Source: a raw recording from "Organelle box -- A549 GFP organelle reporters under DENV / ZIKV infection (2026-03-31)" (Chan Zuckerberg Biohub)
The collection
Live A549 human lung adenocarcinoma cells, each well carrying one GFP-tagged organelle marker, were imaged in 3D every 6 h on a spinning-disk confocal, in two uninfected wells, a Dengue-infected well and a Zika-infected well. It is a general imaging resource; this field was not chosen for any particular event.

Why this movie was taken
It is one field of an uninfected control well (B5), for comparison with infected wells carrying the same marker. Left panel: GFP-tagged CLTA, a marker for clathrin-coated vesicles, as a maximum projection that may not span the cells' whole depth; gamma 0.7, fixed contrast, brightest parts can saturate. Right panel: label-free phase of the same field, one plane, reconstructed from brightfield. Scale 0.352 µm per pixel (each panel about 210 µm wide). Only 4 frames, at 0, 6, 12 and 18 h after the first; cells may move, divide or detach unseen between them. No virus was added to this well. There is no nuclear or infection channel, and no correction for bleaching, drift or focus. Fields of one well may overlap and are not independent replicates.

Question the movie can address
Without virus, what do the distribution and brightness of the CLTA signal, and the cells' shape, number and coverage, look like at each time point, and do they change over 18 h?

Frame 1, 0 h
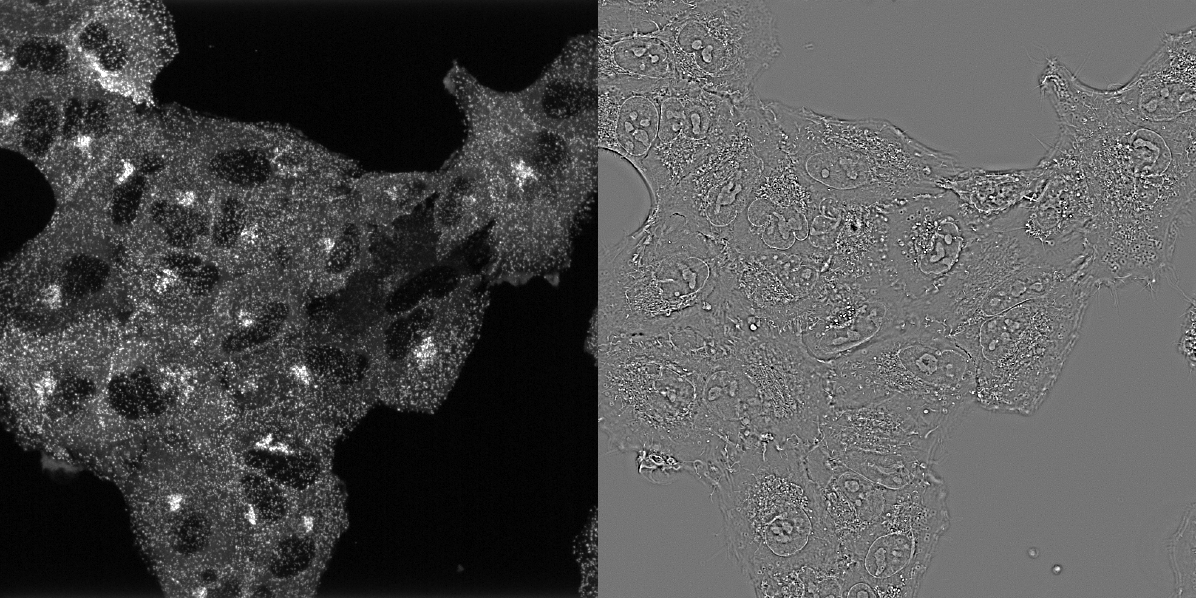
These A549 lung carcinoma cells are sorting membrane cargo at two main sites, both reported by GFP-tagged clathrin light chain A. Clathrin triskelia, each carrying light chains, assemble into coats that bud vesicles from the plasma membrane during endocytosis, and from the trans-Golgi network and endosomes. In other cell types, a single plasma-membrane pit lasts about a minute and flat plaques several minutes [PMC2731173], so frames 6 h apart can report only the steady-state distribution, not individual budding events. Dengue and Zika commonly enter cells by clathrin-mediated endocytosis, and this virus-free well sets the baseline.

At the start, CLTA sits in many small puncta across each cell, probably mostly coated pits and vesicles, with some endosomal coats. Most cells also have a dense cluster beside the nucleus, probably trans-Golgi and nearby endosomes. A fainter haze fits unassembled cytosolic clathrin. Nuclei exclude that haze, and the puncta over them probably lie above or below in the projection. One broad territory toward the right of the sheet, with a single clear elongated nucleus, has less than half the usual haze and few puncta; uneven reporter expression is likely, though cell height could contribute.

The cells form a flat, cohesive but incomplete sheet over roughly two thirds of the field, with open substrate around it. Phase shows intact nuclei with prominent nucleoli, granular cytoplasm, and thin fibres at some free margins; no cell is clearly rounded for mitosis.

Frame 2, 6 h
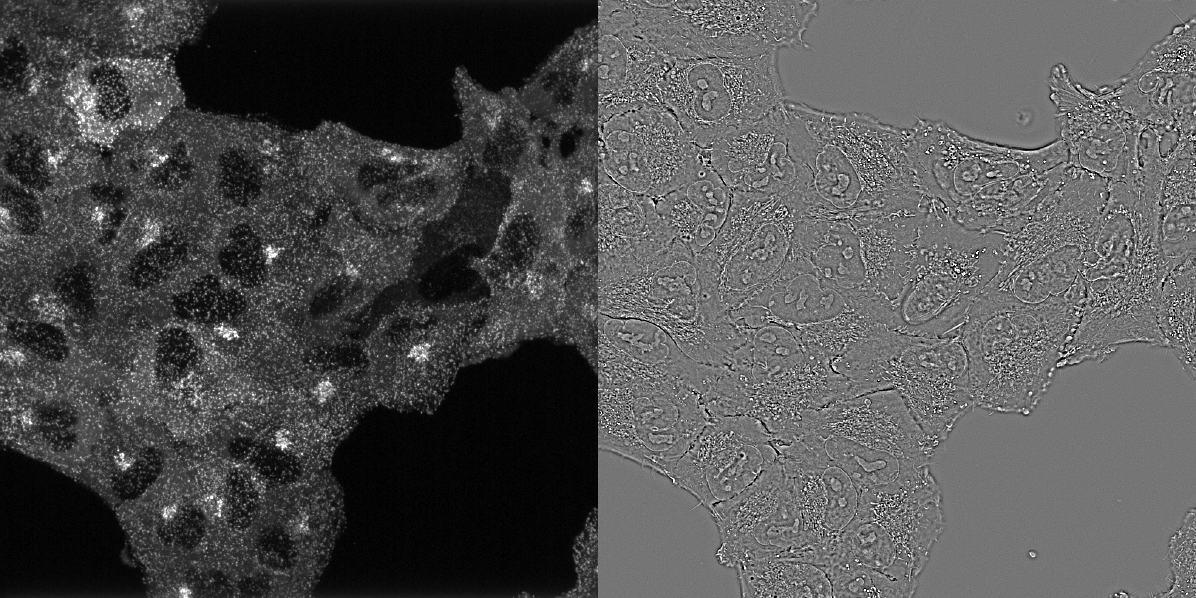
The uninfected cells are spreading and rearranging as a cohesive sheet while keeping their clathrin organisation. Cells at the right have extended down the free margin and broadened their contact with the central group, the small gap at the left edge has closed, and the upper margin between the central and right-hand groups has advanced about 10 µm into open substrate. Crawling by margin cells probably drives this, though cells entering the field and unseen divisions may contribute. Cohesion is not perfect: two small openings, a few micrometres across and empty of CLTA, lie between right-hand cells. Near the upper margin, two nuclei now lie close together within a rounded outline; they could be recent daughters, a binucleate cell or overlapping cells.

CLTA remains in scattered puncta and compact juxtanuclear clusters, consistent with maintained surface and trans-Golgi/endosomal coats. Puncta are as densely spread as before but about 12% dimmer, while the haze barely falls. Uninfected fields from this and another well dim similarly, so a shared cause such as bleaching, focus or time in culture is likely, and the change does not show reduced endocytosis. A dim cell persists between bright neighbours, low in both puncta and cytosolic haze while phase shows an intact nucleus. This strengthens the case for low reporter expression over a height effect, without implying that the cell lacks endogenous clathrin.

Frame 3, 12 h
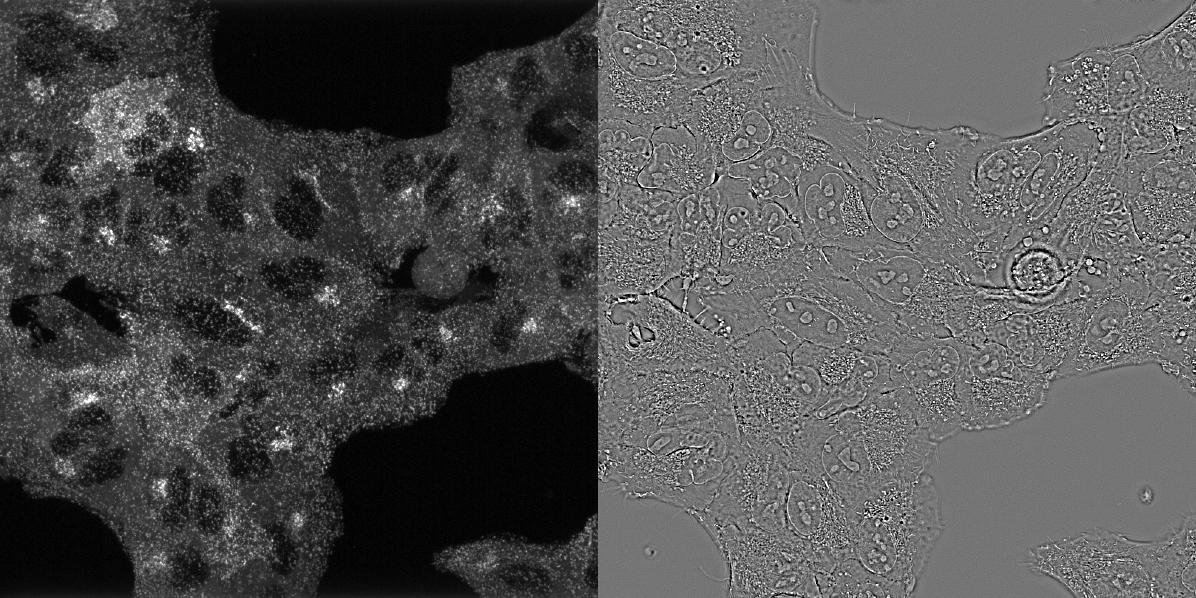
One cell in the right-hand part of the sheet has rounded up, probably for mitosis. Phase shows a refractile sphere about 20 µm across, and its CLTA is a nearly even haze with no juxtanuclear cluster. Small openings of bare substrate and stretched strands flank it, as expected when a cell retracts but stays tethered. The lost cluster would fit the Golgi dispersal known from other mitotic cells. But neither a chromosome plate nor the spindle-bound CLTA reported in mitotic U2OS cells [PMC2994903] can be seen, and refractile beads lie nearby, so a dying or detaching cell, or a focus effect on so tall a cell, is also possible. It sits about where the dim cell was. Its haze is more than twice as bright as that cell's, which thickening could explain, and 6 h is too long to establish identity.

The sheet keeps remodelling. The flanks of the upper gap have closed in by about 10–30 µm while its central lower edge held still, and a separate cell has spread in at lower right. At the left, neighbours have pulled apart, opening about 200 µm² of CLTA-free gaps crossed by thin strands, so local tension or retraction probably exceeded cell–cell adhesion there.

Most cells retain CLTA puncta and compact clusters. One or two clusters are drawn out along or over nuclei, as one already was at 0 h, perhaps as the trans-Golgi stretches with cell shape. Gaps and a rounded cell therefore occur without added virus.

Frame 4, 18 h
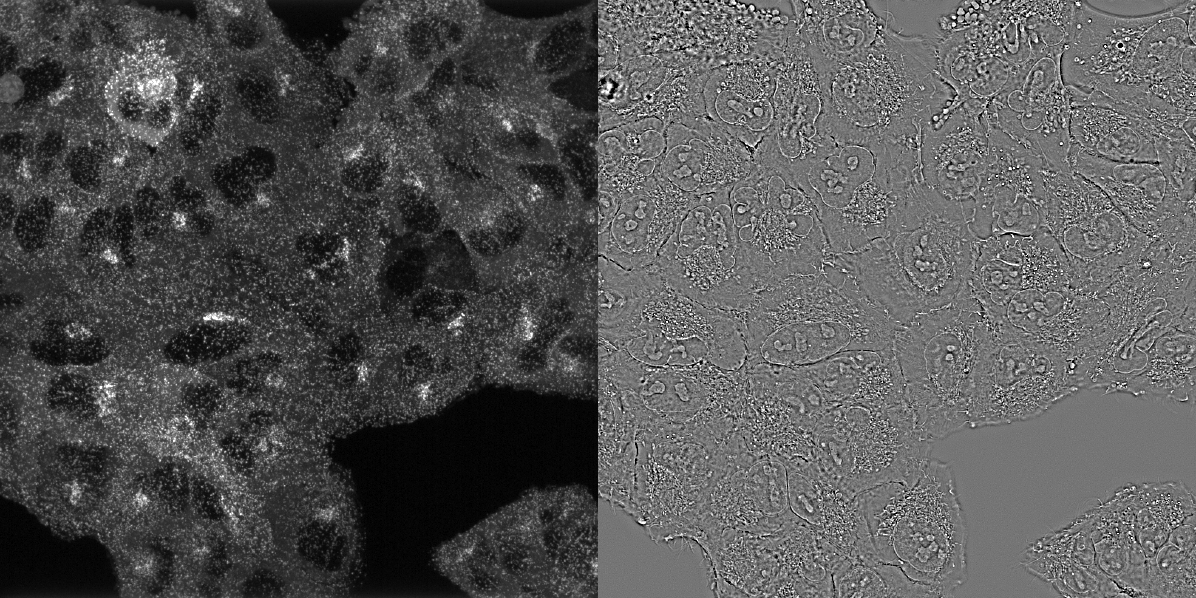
The uninfected sheet is closing its gaps while keeping its clathrin organisation. Cells now occupy most of the open substrate at the upper margin, leaving small clefts, and the left-hand gaps have sealed, so that separation was reversible. About five nuclei now lie where substrate was bare, so whole cells have moved into the upper gap, not just lamellae; crawling probably brings them in, with unseen division or entry from outside the field supplying cells. Some cells beside the remaining cleft carry strings of refractile beads, perhaps blebs or vacuoles. The lower-right island has broadened and holds several nuclei but remains separate.

The rounded cell is gone. A flat, CLTA-poor territory occupies its place, with one lobed or two abutting nuclei in phase and haze as low as in the dim cell at 6 h. This fits respreading after mitosis by a low-expressing cell, but two separate daughters cannot be made out, and detachment and replacement by neighbours cannot be excluded. At the upper left, the brightest cell looks more compact, with puncta dense at its rim and a strong cluster set in the notch of a lobed nucleus; contraction or crowding could concentrate its signal. A round body with even CLTA haze at the left edge is only about 11 µm across and strongly contrasted in phase, so a cell fragment or dying cell is likelier than a mitotic one.

Elsewhere, puncta and juxtanuclear clusters persist, some still stretched along nuclei. This field therefore shows no sustained CLTA redistribution over 18 h, although steady-state images cannot measure endocytic rate.

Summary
These uninfected A549 cells combine continuous clathrin-dependent sorting with slow remodelling of an epithelial sheet. CLTA puncta fit coats at the plasma membrane and endosomes; juxtanuclear clusters fit trans-Golgi and nearby endosomal coats; the haze fits unassembled clathrin. Individual coats turn over far faster than the 6 h sampling, so persistence here means a maintained population.

At 0 h the sheet was cohesive but left about a third of the field bare. By 6 h cells had spread along the right-hand and upper margins and closed a gap at the left. At 12 h the flanks of the upper gap had closed in, cells at the left had separated, and one cell had rounded between small openings, with even CLTA haze and no evident cluster. By 18 h the left gaps had sealed, cells had filled most of the upper gap, and a flat, dim territory lay where the rounded cell had been. Spreading, migration and unseen divisions could all contribute. Most cells kept puncta and clusters throughout.

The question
The movie answers this partly. All four frames show cytoplasmic CLTA puncta with juxtanuclear clusters in most cells, and strong cell-to-cell brightness differences. Puncta density stays near 195 per 1,000 µm², but puncta and clusters dim by about 20–25% over 18 h, about half of it in the first 6 h, while the haze falls only about 5%. Three other uninfected fields show puncta dimming by 22–29%, so the cause is probably shared: bleaching, focus, cell thickness or time in culture. Bleaching alone should dim haze and puncta alike, so it may not be the whole explanation. Most cells stay flat with intact nuclei; rounding is clear at 12 h, and a small round body at 18 h is more likely a fragment or dying cell. CLTA-positive coverage rises from about 64% to 70%, 75% and 89% of the field despite the temporary gaps at 12 h. A rough count by eye gives about 28 nuclei at 0 h and 50 at 18 h, so area per nucleus falls from roughly 1,000 to 800 µm². The gain in cover therefore needs extra cells as well as spreading, but division cannot be separated from entry into the field. A few fields cannot establish the full control range, and these images do not measure endocytic rate.

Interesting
1. The rounded cell at 12 h lacks an evident CLTA cluster, and a dim flat territory occupies its site at 18 h. This could be mitosis with Golgi dispersal by a low-expressing cell. No chromosome plate or spindle-bound CLTA is visible, but a rounded cell with a plate-like band in another uninfected well shows similar haze and flanking gaps; confidence is moderate for mitosis and low for lineage. Imaging every few minutes with DNA and trans-Golgi markers would test it.

2. Some juxtanuclear clusters are drawn out along or over nuclei, most clearly at 12 and 18 h, although one already looks elongated at 0 h. Trans-Golgi or endosomal membranes may follow cell polarity or tension. The shape is clear, the cause uncertain. TGN46 and endosome co-labelling, with microtubule or myosin inhibition, would help.

3. A very bright cell recurs at upper left. Its nucleus is a single oval at 0 and 6 h and lobed at 12 and 18 h, and by 18 h the cell is compact, with dense rim puncta and its cluster in the nuclear notch. It is probably one high-expressing cell, with contraction or crowding concentrating its signal; confidence is moderate for identity and low for mechanism. Continuous tracking, total-CLTA measurement and transferrin uptake could separate expression, shape and altered trafficking.

